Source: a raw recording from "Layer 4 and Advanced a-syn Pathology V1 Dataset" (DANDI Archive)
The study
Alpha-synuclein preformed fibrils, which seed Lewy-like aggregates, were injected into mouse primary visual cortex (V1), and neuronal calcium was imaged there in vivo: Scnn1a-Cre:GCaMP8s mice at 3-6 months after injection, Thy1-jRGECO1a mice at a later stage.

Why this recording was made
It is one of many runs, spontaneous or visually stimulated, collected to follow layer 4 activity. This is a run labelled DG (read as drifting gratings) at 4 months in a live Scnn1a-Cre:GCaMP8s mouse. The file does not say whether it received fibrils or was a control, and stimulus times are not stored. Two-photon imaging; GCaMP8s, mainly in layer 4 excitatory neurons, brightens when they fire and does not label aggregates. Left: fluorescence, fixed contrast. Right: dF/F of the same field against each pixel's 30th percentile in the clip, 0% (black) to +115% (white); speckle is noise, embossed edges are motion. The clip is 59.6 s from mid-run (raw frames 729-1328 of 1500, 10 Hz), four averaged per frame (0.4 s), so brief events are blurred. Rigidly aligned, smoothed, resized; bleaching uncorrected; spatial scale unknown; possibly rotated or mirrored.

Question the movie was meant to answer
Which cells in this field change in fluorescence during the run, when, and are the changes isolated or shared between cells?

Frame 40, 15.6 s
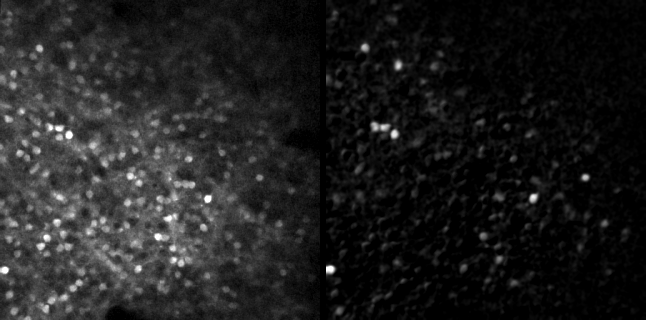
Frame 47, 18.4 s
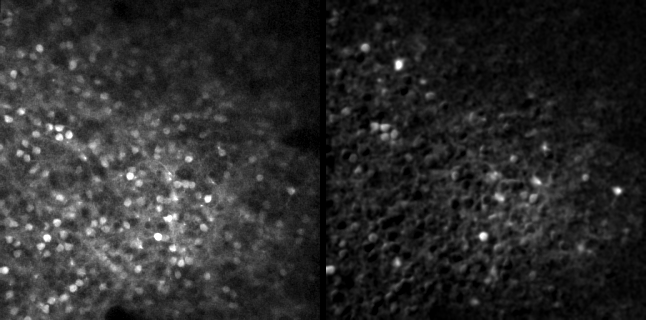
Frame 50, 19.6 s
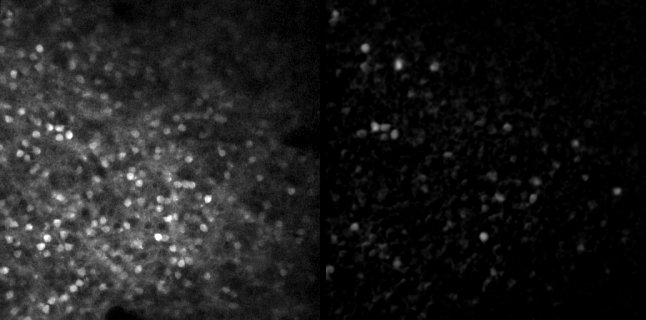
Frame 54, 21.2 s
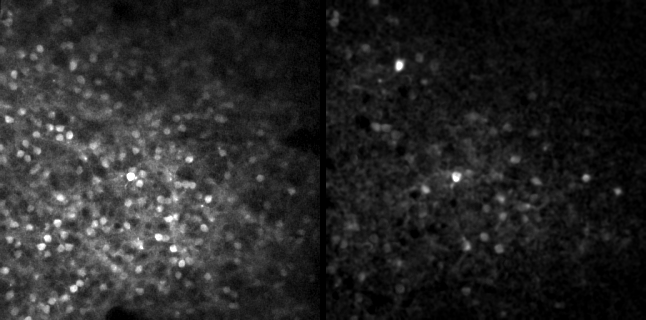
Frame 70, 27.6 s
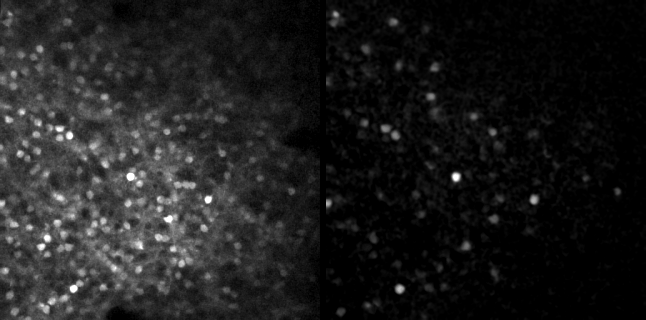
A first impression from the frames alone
A fixed set of small, neurite-like sources lights up again on separate neuropil swells. Seen: small irregular sources brighten in matching places at 13.6 and 18.4 s, and at least two reappear at 29.6 s, when a thin process leads into one of them. They are weak or absent at 16.8, 20.4 and 32.0 s. The notes discussed 18.4 and 29.6 s separately. Established: dendrites of spiking neurons fill with calcium and clear it faster than somata. Inference: these could be dendrites or small cells that follow the shared rhythm more faithfully than most large somata do, and so a visible component of the neuropil rhythm. Motion accompanies 13.6 and 18.4 s, so repeated refocusing onto the same structures is the main rival; 29.6 s looks much less embossed.

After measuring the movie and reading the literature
Small sources brighten again with grating-timed glow
Six small spots in mouse visual cortex, one with a visible thin branch, brighten more than once during a minute, and five of them tend to follow a background glow that returns about every four seconds, probably because of the visual stimulus, although whether they are cell bodies or branches is not settled.

The decisive tests cannot be run: stimulus times, a z-stack and the full raw movie are not supplied. What follows is what one 59.6 s excerpt allows.

Six sources marked by eye brighten repeatedly. Three of six (P, with the thin process; E; R) rise at frames 35, 47 and 75 against nearby silent cells; the other three miss one swell. Among 111 active regions, joint recruitment exceeds chance at two of three thresholds (26 vs 15.7, 4 vs 0.9), not at the middle one (9 vs 6.0, p=0.10). This is repeated, patchy recruitment rather than a fixed set.

Motion is unlikely to be the whole cause. P and its process rise at frames 61 and 75 with residual shift of 0.1 px or less, and regressing shift and a focus proxy leaves most of the tracking. The supplied movie was already aligned, so removed shifts are unknown. Four-frame averaging blurs onsets and can merge adjacent events; smoothing can merge neighbours, and P looks like two blobs. Neither would create repeated rises at one place, but both limit size, decay and timing claims.

The process covaries with P when its tracing event is left out (partial r 0.46, p=0.0075). It has lost more of its rise one frame later in five of seven events; frame 96 goes the other way and frame 35 cannot be read. Faster dendritic decay is published for layer 5. That it is a dendrite is inferred.

Five of six sources are modulated at 4.0 s (D is not, p=0.84), and the same five follow fast background changes at the 86th-98th percentile with selecting swells held out. Heavier background subtraction lowers that to the 66th-92nd, and late in the clip only two exceed the 90th. The background has the 4.0 s period in four of five grating runs and not in the one spontaneous run. Locking to gratings is therefore the likely reading, not a measured one.

Size is mixed: P, E and C are small (14-21 px, median 29), B, D and R ordinary. Small sources tracking better held here but in none of five other movies. Whether the small ones are branches or grazed cell bodies is open.

The nearest opened paper reports layer 4 Scnn1a cells and neuropil responding to gratings. What remains new is one resolved example, in one field of one mouse, with no bearing on alpha-synuclein because treatment is not recorded.

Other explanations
1. Small or partly out-of-plane dendrites following the rhythm better than somata (the reader's reading). For: P, E, C small (2nd-12th percentile); size relation in this movie (Spearman -0.38, p=0.003, n=59); one frame after peak the process keeps less of its rise than P in 5 of 7 events: 47 (.52/.80), 61 (.36/.81), 66 (.46/.66), 75 (.55/.82), 124 (.43/.71). Against: 2 of 7 do not show it (35 not interpretable, 96 .53/.42); size relation absent in 5 of 5 other movies; B and R track well but are of ordinary size; a process in focus only near P is equally expected from a cell body. About 15%.
2. Refocusing or lateral motion. For: embossing at 35 and 47, residual shift about 0.4-0.6 px there. Against: at 61 the process and P rise with shift 0.0, 0.1 px and at 75 with -0.1, 0.0; source-shift r at most 0.32, source-focus r -0.25 to 0.04; r with neuropil after regressing shift and focus 0.37-0.50; silent neighbours rise 0.01-0.08. Focus was proxied by image similarity only and shifts removed before encoding are unknown. About 8%.
3. Neuropil contamination. For: silent ROIs still correlate 0.23 with neuropil after annulus subtraction, and heavier subtraction lowers the ranks. Against: compact shapes and local steps far above silent neighbours at most events. It inflates tracking but does not create the sources. About 5%.
4. Intrinsic rhythm or arousal. For: strong responses cluster in frames 25-78, and 4.0 s is absent in one grating run. Against as sole cause: the same period in different mice under DG. About 2% alone; may set the slow envelope.
Alpha-synuclein effect: untestable, treatment not recorded.

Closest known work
PMC6971207 (opened, passages), the nearest: layer 4 Scnn1a-Cre GCaMP6f somata and neuropil both respond to phase-reversing gratings, with opposite plasticity. Same cell class; differs in one-photon endoscope, no individual small source or process followed.
PMC5519560 (opened, passages): drifting gratings in V1 L2/3, neuropil responses stronger and more reliable than neighbouring somata. Same stimulus class; different layer, neuropil as patches.
PMC6974354 (opened, passages): V1 layer 5 soma-dendrite transients highly correlated, somatic rise and decay slower; differs in layer, and compartments were identified.
PMC13171287 (abstract only): choristers and soloists in macaque V1/V4; a spectrum of population coupling, electrophysiology.
PMC8643497 (abstract opening only): cortical dysfunction after alpha-synuclein seeding in vivo; different injection site.
Left as new: only a single layer 4 example of a resolved source with process following a grating-timed neuropil rhythm.

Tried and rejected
My first draft said all sources are dim and cell-sized; direct measurement refutes this for P and B (not dim) and P, E, C (small). It also said joint recruitment matches independence; a permutation test shows excess at 2 of 3 thresholds. Size-versus-neuropil: main only (p=0.003); others p=0.12-0.81. Lag of sources to neuropil: 0 frames for all six at 0.4 s resolution. Field match to rec_16239212 and rec_16239209: no convincing peak. Seed map of P: process and a few other cells, no wide shared arbor. Not run, data unavailable: all 1500 raw frames, z-stack.

